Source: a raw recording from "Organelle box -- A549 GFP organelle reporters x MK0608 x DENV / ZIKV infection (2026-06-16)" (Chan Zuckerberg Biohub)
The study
Live A549 human lung adenocarcinoma cells, carrying one GFP organelle marker and one mCherry virus reporter per well, are filmed with or without dengue or Zika virus, and with MK-0608 (an inhibitor of viral genome replication) or its solvent DMSO.

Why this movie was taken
It is one of 16 fields of well D3 (dengue virus plus 30 uM MK-0608); fields may overlap and are not independent replicates. With this marker, the comparison wells are uninfected with DMSO (A3), uninfected with MK-0608 (B3) and dengue with DMSO (C3). Top left: GFP-G3BP1, a stress granule marker (maximum projection, which may not span the cells' whole depth). Top right: label-free phase, one plane. Bottom left: mCherry reporter pAL40, a DENV infection sensor; from general knowledge, such sensors are anchored in the endoplasmic reticulum and move into the nucleus once the viral protease cuts them. Bottom right: merge, GFP green, mCherry magenta. Spinning-disk confocal, 0.353 µm per pixel. Only four frames, at 0, 6, 12 and 18 h after the first; filming began a few hours after virus was added, dose not given. Cells can move, divide or detach unseen between frames. Gamma is 0.7, contrast is fixed, the brightest parts can saturate, and bleaching, drift and focus are uncorrected.

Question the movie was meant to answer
In dengue-exposed cells given MK-0608, do the distributions of the infection sensor and of G3BP1, and the cells themselves, change over 18 h, and if so, when and in which cells?

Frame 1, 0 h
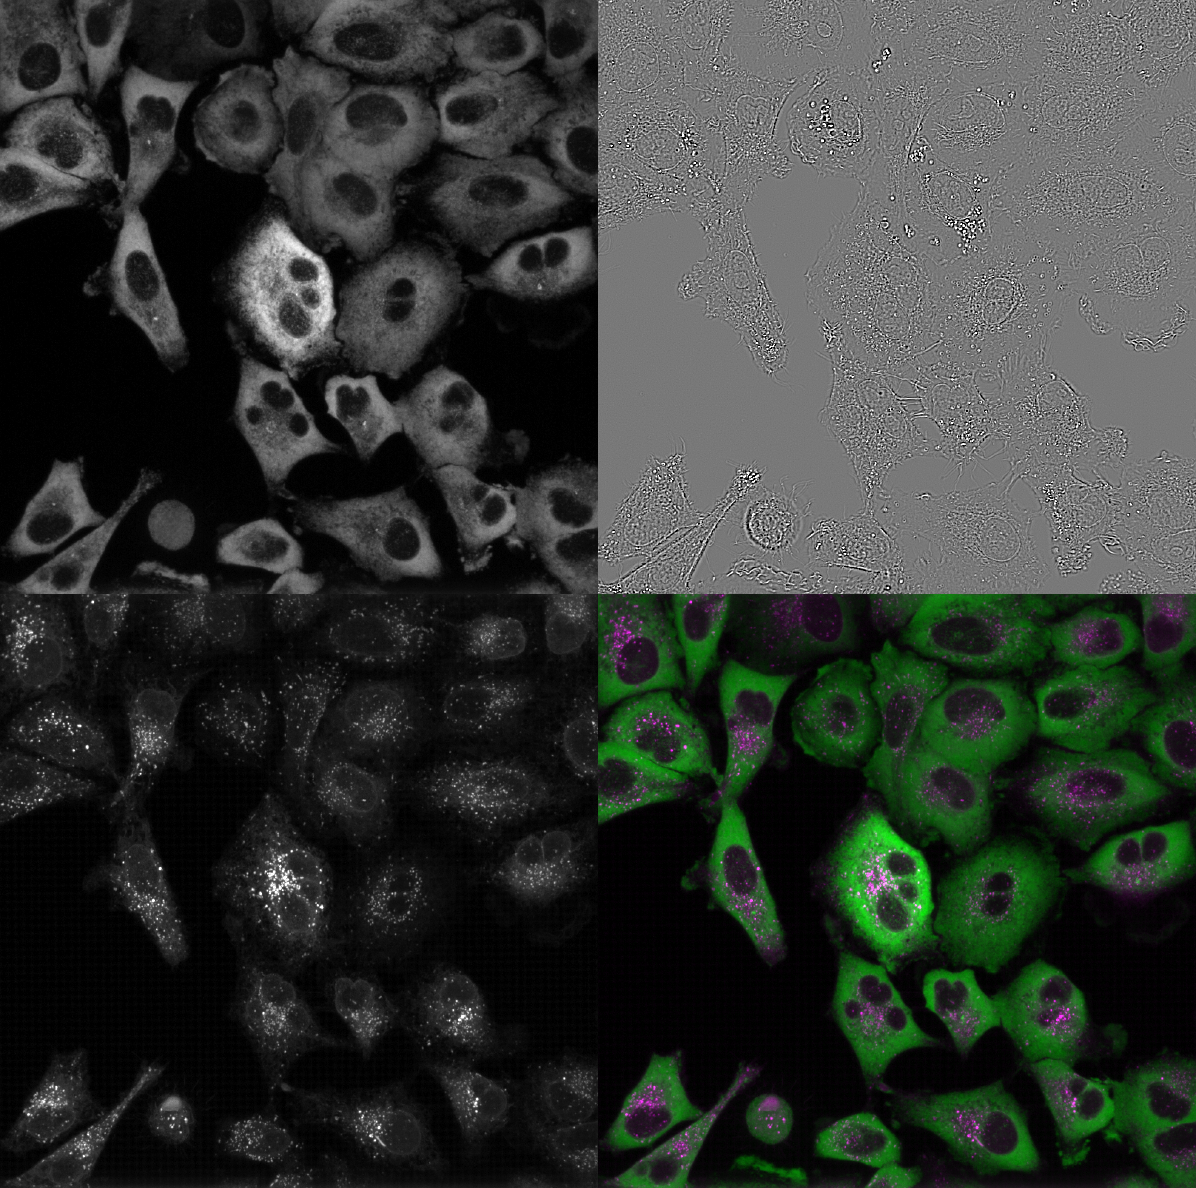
These A549 cells carry two readouts of dengue infection. G3BP1 is an RNA-binding protein that normally stays dispersed in the cytoplasm; when translation initiation stalls, for example after PKR senses double-stranded RNA and eIF2α is phosphorylated, it condenses with untranslated mRNA into stress granules, a response flaviviruses often suppress. The sensor should stay at the ER until viral NS2B-NS3 protease frees its mCherry part to enter the nucleus. MK-0608, a nucleoside analogue, should stop the viral polymerase copying the genome, so incoming RNA could still be translated, but probably into too little protease to trip the sensor. The film tests whether that block holds for 18 h.

At this point the cells show neither response clearly. G3BP1 fills the cytoplasm and is largely excluded from nuclei, with only isolated small spots in a few cells. The sensor marks faint nuclear rims, consistent with ER, plus many perinuclear puncta, perhaps mCherry accumulating in lysosomes; nuclei remain dim. Most cells are spread and attached. Several have multiple or lobed nuclei, including the cell brightest for G3BP1, probably existing aneuploidy or failed division rather than infection. One rounded cell lacks G3BP1 nuclear exclusion, so it may be in mitosis or dying. Which cells took up virus cannot be told.

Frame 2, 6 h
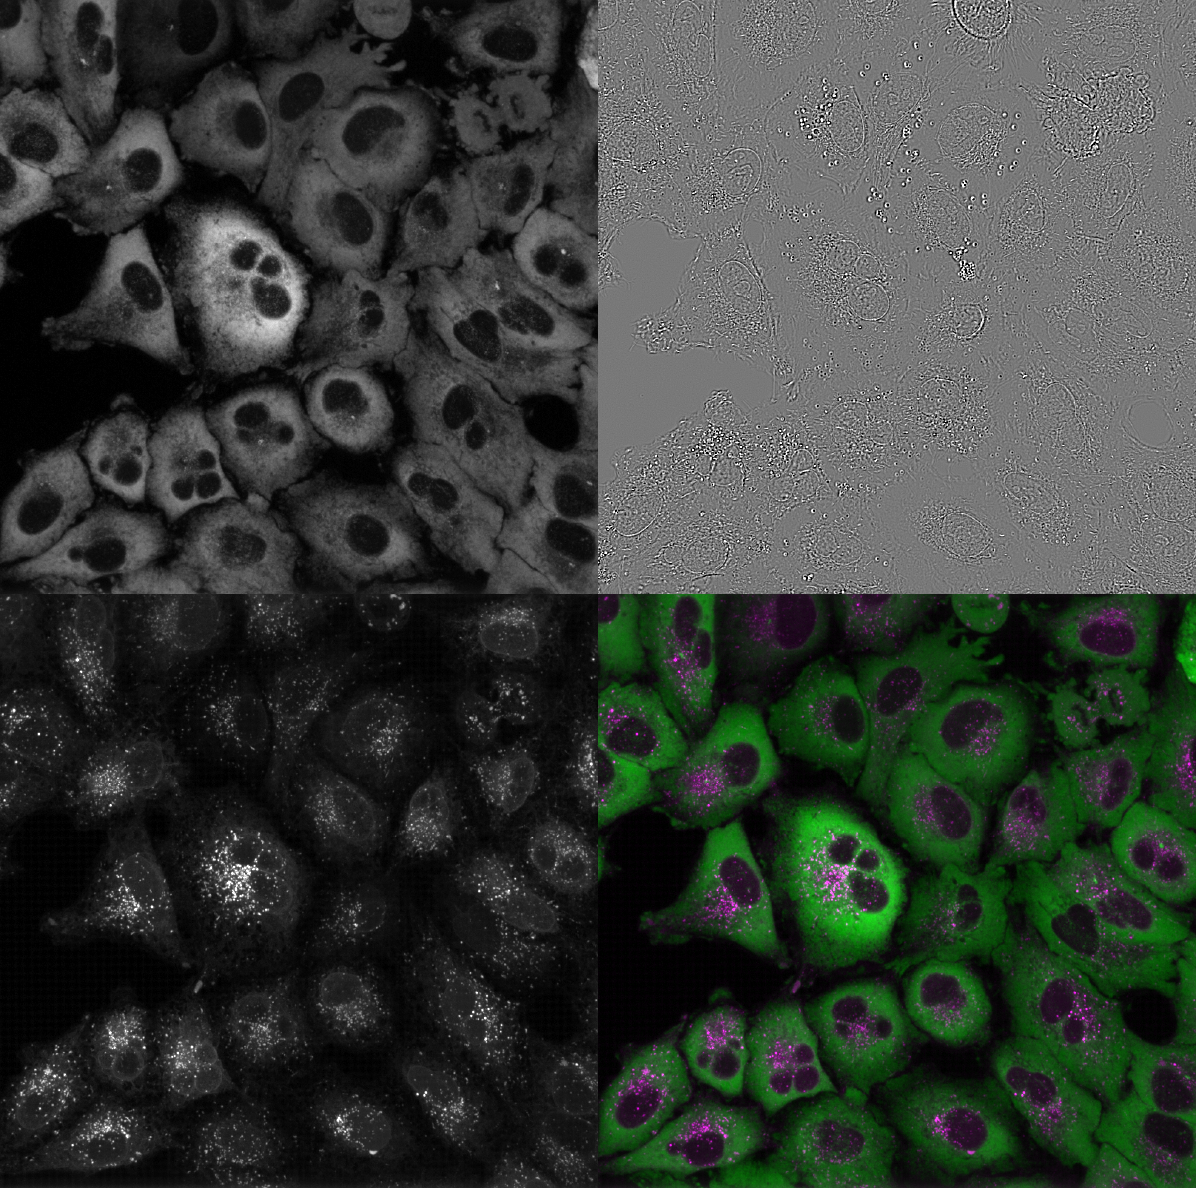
The cells are still moving, spreading and apparently dividing, with no clear infection response. The sensor keeps its nuclear rims and perinuclear puncta while nuclei stay dim, so protease activity has not reached a level that visibly releases mCherry. In the drug-free dengue well, the sensor has already filled some nuclei by this time, so the virus alone has had long enough in a part of the cells. MK-0608 is therefore probably holding viral protein down here, although each condition is a single well and some of these cells may simply be uninfected.

G3BP1 stays diffuse and outside nuclei, with only isolated spots as before, arguing against widespread stress granule assembly. The brightest cell keeps its cluster of separate nuclei but has spread wider, which may explain its somewhat weaker G3BP1 signal.

Cells have closed much of the central gap. One rounded cell has a dark bar across its G3BP1, probably a metaphase plate. Nearby, two small, ruffled, paired cells look like daughters re-spreading after division, although blebbing death is possible. The rounded cell seen at 0 h is no longer identifiable, so its fate stays open.

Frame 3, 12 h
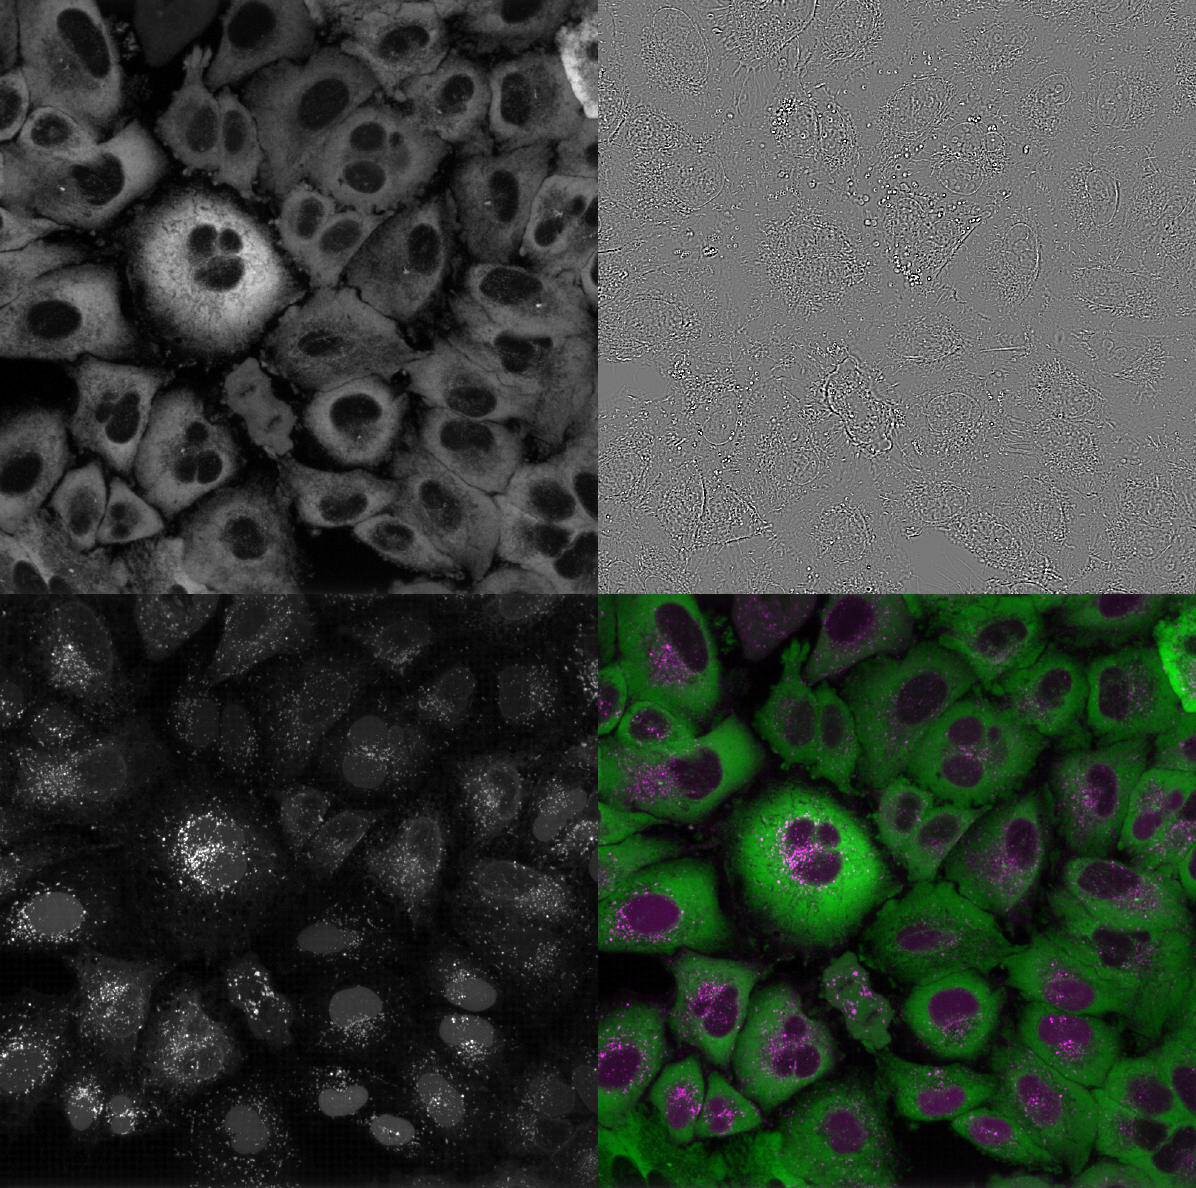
Dengue protease has probably become active in many of these cells. The sensor's mCherry now fills whole nuclei that at 6 h showed little more than a rim, as expected if NS2B-NS3 cuts it from the ER anchor. The uninfected wells, with or without MK-0608, keep dim nuclei at this time, so the move depends on virus rather than on the drug, crowding or time in culture. The response is uneven: roughly two in five cells have clearly filled nuclei, some are weakly filled, and about as many as the clear ones, including a small adjacent pair, still show mainly a rim. The perinuclear puncta persist.

MK-0608 does not keep the sensor silent, but it probably slows it: in the drug-free dengue well most nuclei are already strongly filled. Replication may be escaping a partial block, or incoming genomes may be slowly translated into enough protease; the sensor cannot tell these apart.

G3BP1 stays diffuse even in sensor-positive cells, so stress granules are not widespread, perhaps through lack of sensing or viral suppression. Division continues: one cell shows two separated dark chromosome bars, consistent with anaphase.

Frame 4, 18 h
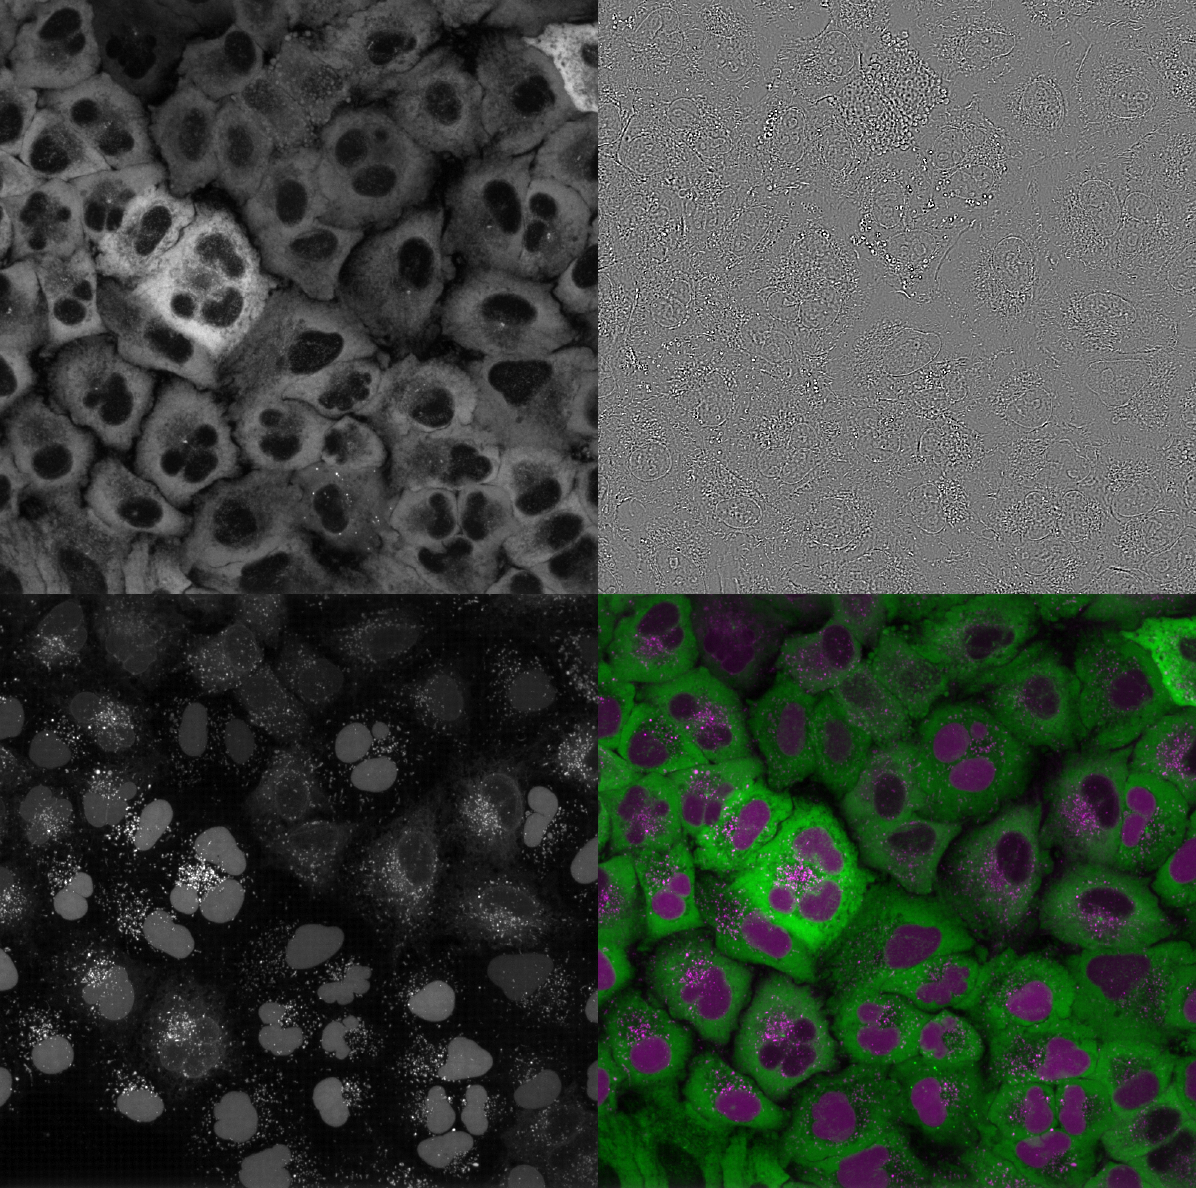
Sensor cleavage has spread and gone further, so dengue protease is probably accumulating in most cells here despite MK-0608. About two thirds of the cells now have filled nuclei, many strongly, and their rims and ER haze have faded, as expected if the anchored pool is being used up. The brightest G3BP1 cell and the multinucleate cell above it, already partly filled at 12 h, are now strongly positive. A minority, including the small adjacent pair and another multinucleate cell, keep rims and ER haze, so they may be uninfected, later, or better protected. The uninfected wells still keep dim nuclei, with or without the drug. The drug-free dengue well looked about this advanced by 12 h, so MK-0608 probably delays the response by roughly one frame interval rather than preventing it.

Many positive nuclei are notched or lobed, with puncta gathered in the hollow, but uninfected A549 cells show this just as often, so nuclear shape is no evidence of replication sites here.

G3BP1 stays mostly diffuse. One sensor-positive cell now has scattered bright foci, probably stress granules; such cells are more numerous in one of the drug-free dengue fields. Two neighbouring cells without strong nuclear mCherry are covered in small blebs, either dying or re-spreading after division.

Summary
Dengue's NS2B-NS3 protease should cut the sensor's ER anchor and let mCherry enter the nucleus, while G3BP1 should gather into stress granules if translation stalls. MK-0608 should limit protease supply by blocking genome copying. At 0 and 6 h, the sensor marked nuclear rims, ER haze and perinuclear puncta, with dim nuclei. At 12 h, it filled the nuclei of roughly two in five cells clearly and others weakly. By 18 h, about two thirds of the cells had mCherry-filled nuclei, and many had lost rim and haze, as expected if the anchored pool is being cut faster than it is replaced. A minority kept the ER pattern. Nuclei in the uninfected wells stayed dim throughout, with or without drug, whereas the drug-free dengue well began filling by 6 h and was mostly filled by 12 h. G3BP1 stayed mainly cytoplasmic and diffuse; one sensor-positive cell had scattered foci at 18 h. The cells stayed mostly attached, closed the gaps and kept dividing, with a probable metaphase at 6 h and an anaphase-like figure at 12 h. Protease activity therefore probably rose, later than without drug, and without a widespread stress granule response or obvious cell loss.

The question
Yes for the sensor: it moves into nuclei between 6 and 12 h in some cells and in most by 18 h, unevenly among neighbours. The move needs virus, since it is absent from the uninfected fields compared, and MK-0608 probably delays it by about 6 h instead of preventing it. A partial block is plausible: this compound's reported half-inhibitory concentrations for flaviviruses are 5 to 15 µM [PMC4862633]. Only one well per condition was filmed, so unequal infection between wells could also contribute. G3BP1 hardly changes, apart from foci in one positive cell at 18 h, though brief granules could form and dissolve between frames. The drug-free dengue fields show foci in some cells from 12 h, and one has several such cells at 18 h, so the drug may lessen or postpone this too, but the numbers are small. The cells spread, divide and crowd together without general rounding or detachment; one blebbing pair at 18 h may be dying or just divided. The movie does not show whether the protease came from escaping replication or from incoming genomes; that needs direct viral RNA and protein measurements.

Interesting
1. Perinuclear puncta persist at 18 h in cells whose ER haze has faded. They may be mCherry in lysosomes, beyond the protease's reach and resistant to degradation. They are equally present in uninfected wells, so infection does not cause them. Sure they persist, unsure what they are. Test with LysoTracker or LAMP1 staining, and a sensor the protease cannot cut.

2. Filled and unfilled cells tend to sit beside their own kind at 18 h: about 70% of near neighbours match, against 58% expected by chance. Infected cells dividing, local virus spread, or uneven drug uptake could explain this. Low certainty: the clustering is modest, in one field, and nuclear brightness itself was not clustered here or in a second field of the well. Test with frequent lineage tracking, neutralising antibody after entry, and spatial statistics over independent wells.

3. The multinucleate cell brightest for G3BP1 becomes sensor-positive in all its visible nuclei by 18 h without obvious granules. Shared cytoplasm would supply every nucleus, and abundant G3BP1 is evidently not enough for condensation here. Viral suppression could explain it: in Huh7 cells, dengue infection weakens arsenite-induced granules, more so where viral protein is high [PMC5225315]. Absent eIF2α phosphorylation is the alternative; low certainty from one cell. Test with arsenite challenge and phospho-eIF2α and dsRNA staining.

